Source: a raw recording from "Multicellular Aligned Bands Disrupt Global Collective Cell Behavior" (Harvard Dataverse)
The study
The authors confine primary pig aortic valve interstitial cells (cell type inferred from the paper; files are unlabelled) to microcontact-printed circular collagen islands, nominally 400 µm across, on polyacrylamide gels of about 20 kPa, and study their collective behaviour. Separate experiments use time-lapse or calcium depletion; this island is untreated, in standard medium (DMEM, 10% FBS).

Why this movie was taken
It is one of many islands imaged about daily on culture days 1-4, a collection showing how such groups look over days; it was not picked for an event. Grey is 10x phase contrast, with no fluorescent marker shown; about 1 µm per pixel (inferred). The four frames are at 0, 27.4, 50.8 and 80.1 h; day 1 is about 24 h after seeding. Single cells cannot be followed between frames. The island was relocated and cropped each day, so focus, contrast and position vary; black margins are outside the camera field. Background was evened out and one fixed contrast applied. Per the paper, medium was changed every 48 h and a caspase dye (not shown) added before imaging.

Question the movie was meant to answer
How do the arrangement, shape and density of cells on a confined circular island compare from day to day?

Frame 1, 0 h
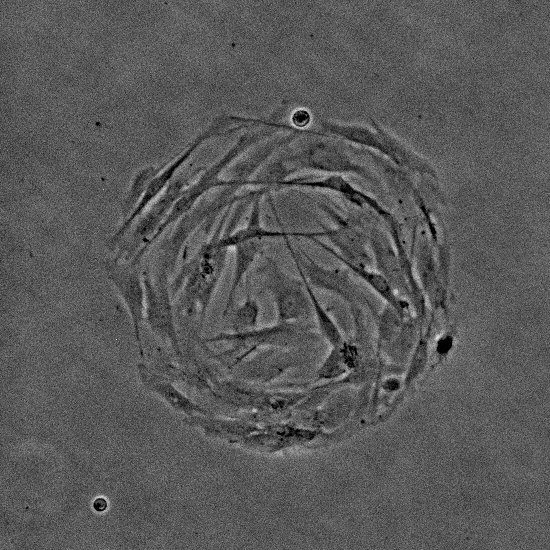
Valve interstitial cells are the fibroblast-like cells that maintain the collagen matrix of the aortic valve leaflet, and they can become strongly contractile myofibroblasts. Here they grip printed collagen, presumably through integrins, and pull on a gel of about 20 kPa with actomyosin stress fibres, while cadherin junctions can pass tension between neighbours. Bare polyacrylamide offers no foothold, so the group can only rearrange, pile up, divide or lose cells within the disc. The series asks how that balance shifts over days.

About a day after seeding, the cells have already spread into a nearly continuous sheet that fills the island. At the rim they are elongated and lie along the boundary in curved, overlapping bands, as expected when spindle-shaped cells meet an edge they cannot cross. Their straight outer margins, spanning like chords between attachment points, suggest they are under tension. In the centre, where the edge guides them less, cells are broader and flatter with mixed orientations, and their nuclei can be made out. Several thin, dark spindle cells cross their neighbours, so some overlap has probably begun. A few round, bright-ringed cells at the edge and off the pattern are unspread; they may be dying, loosely attached or, at the rim, dividing, which phase contrast alone cannot settle.

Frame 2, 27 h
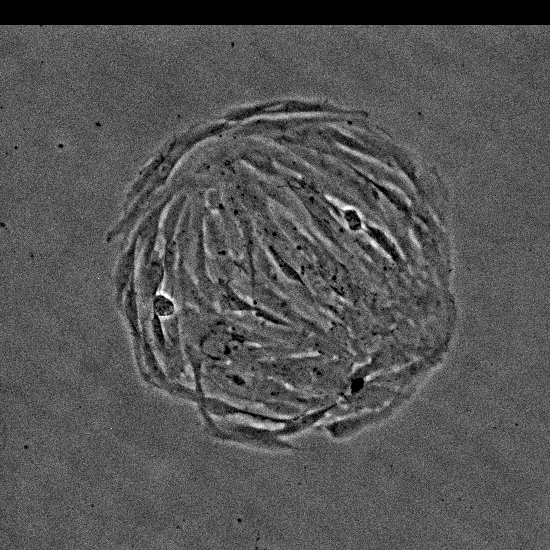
The cells have packed into a more ordered, apparently denser sheet without extending the island, and the interior has already taken on a common axis. Where broad, flat cells with no net orientation occupied the centre a day earlier, narrow spindles now lie side by side. They fan out from one side, but most of the central sheet follows a single diagonal (alignment index about 0.8, where 1 is fully parallel, against about 0.1 at 0 h), with a smaller transverse stream beside it. Rim cells still follow the boundary. Crowded elongated cells in other cultures align this way because neighbours block sideways spreading. The circular edge favours a ring, so ring and diagonal must meet inside.

Division in 10% serum probably supplied much of the crowding, although contraction and elongation could also narrow the cells. Stronger bright margins may mean thicker or more retracted cell edges, or partly a change in focus, and strands crossing at the rim indicate continued overlap. Two rounded cells sit among the spindles; they could be in mitosis or detaching. The compact opaque body near the rim closely resembles one that lay elsewhere on the rim at 0 h, so it is more likely lasting debris shifted by moving cells than a freshly dying cell.

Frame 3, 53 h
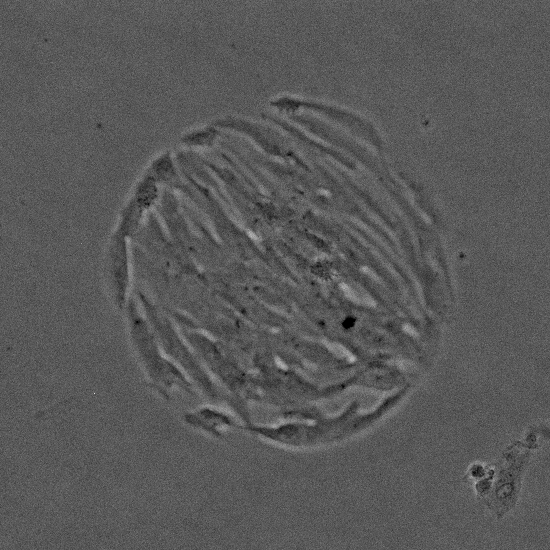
The shared diagonal axis has spread outward from the centre until it takes in almost the whole sheet, still without passing the island's edge. The centre was already mostly diagonal at 27 h. By about 51 h the transverse stream is gone, alignment in the belt between centre and rim has risen from about 0.55 to 0.9, and the rim follows the boundary much less closely. Two flanks of the rim run with the axis, but near the stream's ends, interior cells meet circumferential rim cells at steep angles. Spindle-cell cultures in discs settle into this compromise, with two defects where crowding-driven alignment and edge-imposed tangency disagree (experiments of Duclos et al., reviewed in PMC8767198). Here cell movement, division and mutual pulling probably drove it.

The rim has also become less continuous. On one flank a long, curved cell arcs along the edge and ends in a step where the sheet falls back from the boundary, and pale, smooth spaces lie just inside the rim on another side. These could be small openings under tension or very thin cell margins. Individual borders are harder to trace, which fits closer packing or overlap, but softer focus and contrast prevent a density estimate. The two rounded cells are no longer visible; they may have divided and respread, or detached. Off the island, a flattened cell with rounded bodies beside it suggests a local foothold.

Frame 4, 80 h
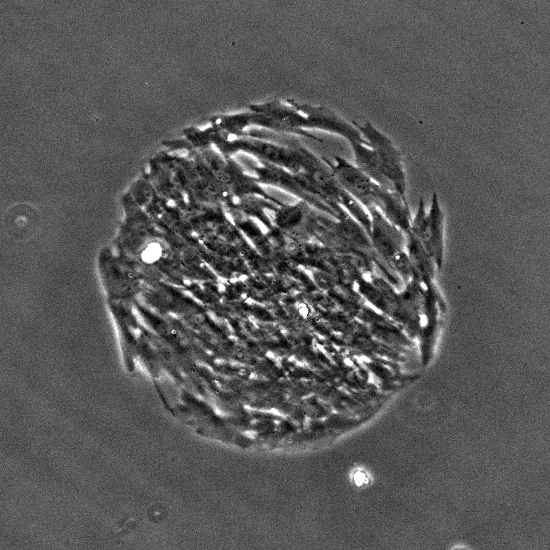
The group has become crowded and uneven: cells pack tightly through the centre and one side while the sheet opens up on the flank that runs alongside the stream. The diagonal axis of 51 h survives almost unchanged, but the long spindles of the interior give way to short, dark, bright-edged profiles. Closely packed, overlapping cells would look like this, probably after continued division on a fixed area. Real shortening is also possible, since cohesive fibroblasts on circular patterns elsewhere turned from spindles to compact shapes within a day (PMC8478414). Sharper focus exaggerates the texture, so layering is likely but unproven.

On the open flank, elongated cells still follow the rim but are separated by smooth, lens-shaped spaces, the largest as featureless as bare gel outside. Their curved margins suggest that cells under tension have pulled apart, although cell loss could also open them. In two of three sibling islands, whole sections of the sheet had drawn back from the edge by this day, leaving concave margins and taut strands, which makes tension the more likely cause. Here the footprint holds. Most of the rim is continuous, with one sharp notch between pointed cells on the flank that already had a step at 51 h, consistent with local retraction against remaining adhesions. The pale spaces seen inside the opposite rim at 51 h have filled in.

A bright rounded cell near the rim and a smaller body near the centre could be mitotic, dying or detaching. The off-island spread cell is no longer visible, so its foothold may have been temporary.

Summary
Valve interstitial cells grip the printed collagen, probably through integrins, and pull on it with actomyosin. Bare gel beyond the edge gives almost no foothold, so the group must reorganise inside the disc. At 0 h, about a day after seeding, spread cells already filled the island, with bands along the rim and broad, mixed-orientation cells in the centre. By 27 h the interior held narrow spindles, most of them already along one diagonal. By about 51 h that axis had spread outward through nearly the whole sheet, meeting rim-following cells steeply near the stream's ends, and the rim had begun to break its outline on one flank. By 80 h the centre and one side were crowded with short, closely spaced profiles along the same axis, while that flank had opened into lens-shaped gaps beside a notch in an otherwise continuous rim. Division in serum probably supplied the crowding, and neighbour contact and the edge the alignment. Contractile tension is a likely cause of the gaps, since two of three sibling islands had drawn back from parts of their edge by the same day, but none of these processes was followed directly.

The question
The movie answers this partly. Arrangement is clearest. Central alignment rose from about 0.1 at 0 h to 0.8 at 27 h and above 0.9 at 51 and 80 h (1 is fully parallel), while the rim's tendency to follow the boundary fell steadily, from about 0.9 to 0.35. The same sequence of order spreading from centre to rim held in the three siblings up to 51 h. Shape shifted from broad central cells at 0 h to narrow spindles at 27 and 51 h. The short profiles at 80 h may be crowded or overlapping cells rather than truly shorter ones. Density appears to rise from 0 to 27 h and again by 80 h, while the footprint stays roughly constant, about 350 µm across at the inferred scale, and gaps open locally. Without a nuclear label, and with soft focus at 51 h and sharper texture at 80 h, cell number and layering remain unmeasured.

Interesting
The axis that took over the island was chosen in the centre before 27 h and then turned by only about 10°. Small marks on the gel stay in place from day to day, so the dish was not rotated and this is the same axis. A central stream may recruit its neighbours outward, against the edge's pull toward a ring. Confidence is moderate for the sequence and low for recruitment. Continuous imaging with labelled nuclei and orientation maps would test it.

At 80 h the gaps lie between roughly parallel cells on one flank, elongated along them, as if side-to-side cohesion fails first. Two siblings differ: their sheets drew back mainly near the ends of the axis, where cells meet the rim head-on, leaving strands along it. The weak point may therefore vary between cell-cell contacts and attachment at the edge. The openings are fairly certain, their cause is not. Traction maps, cadherin imaging and myosin inhibition before opening could separate tension from cell loss.

Dark granular clusters sit within some cells at 0 h, and similar ones at about 51 h. They could be lysosomes, lipid or ingested debris, perhaps marking stress or clearance of dead neighbours. Confidence is low, since surface debris can look alike. LysoTracker, a neutral-lipid dye and confocal sections would distinguish these.

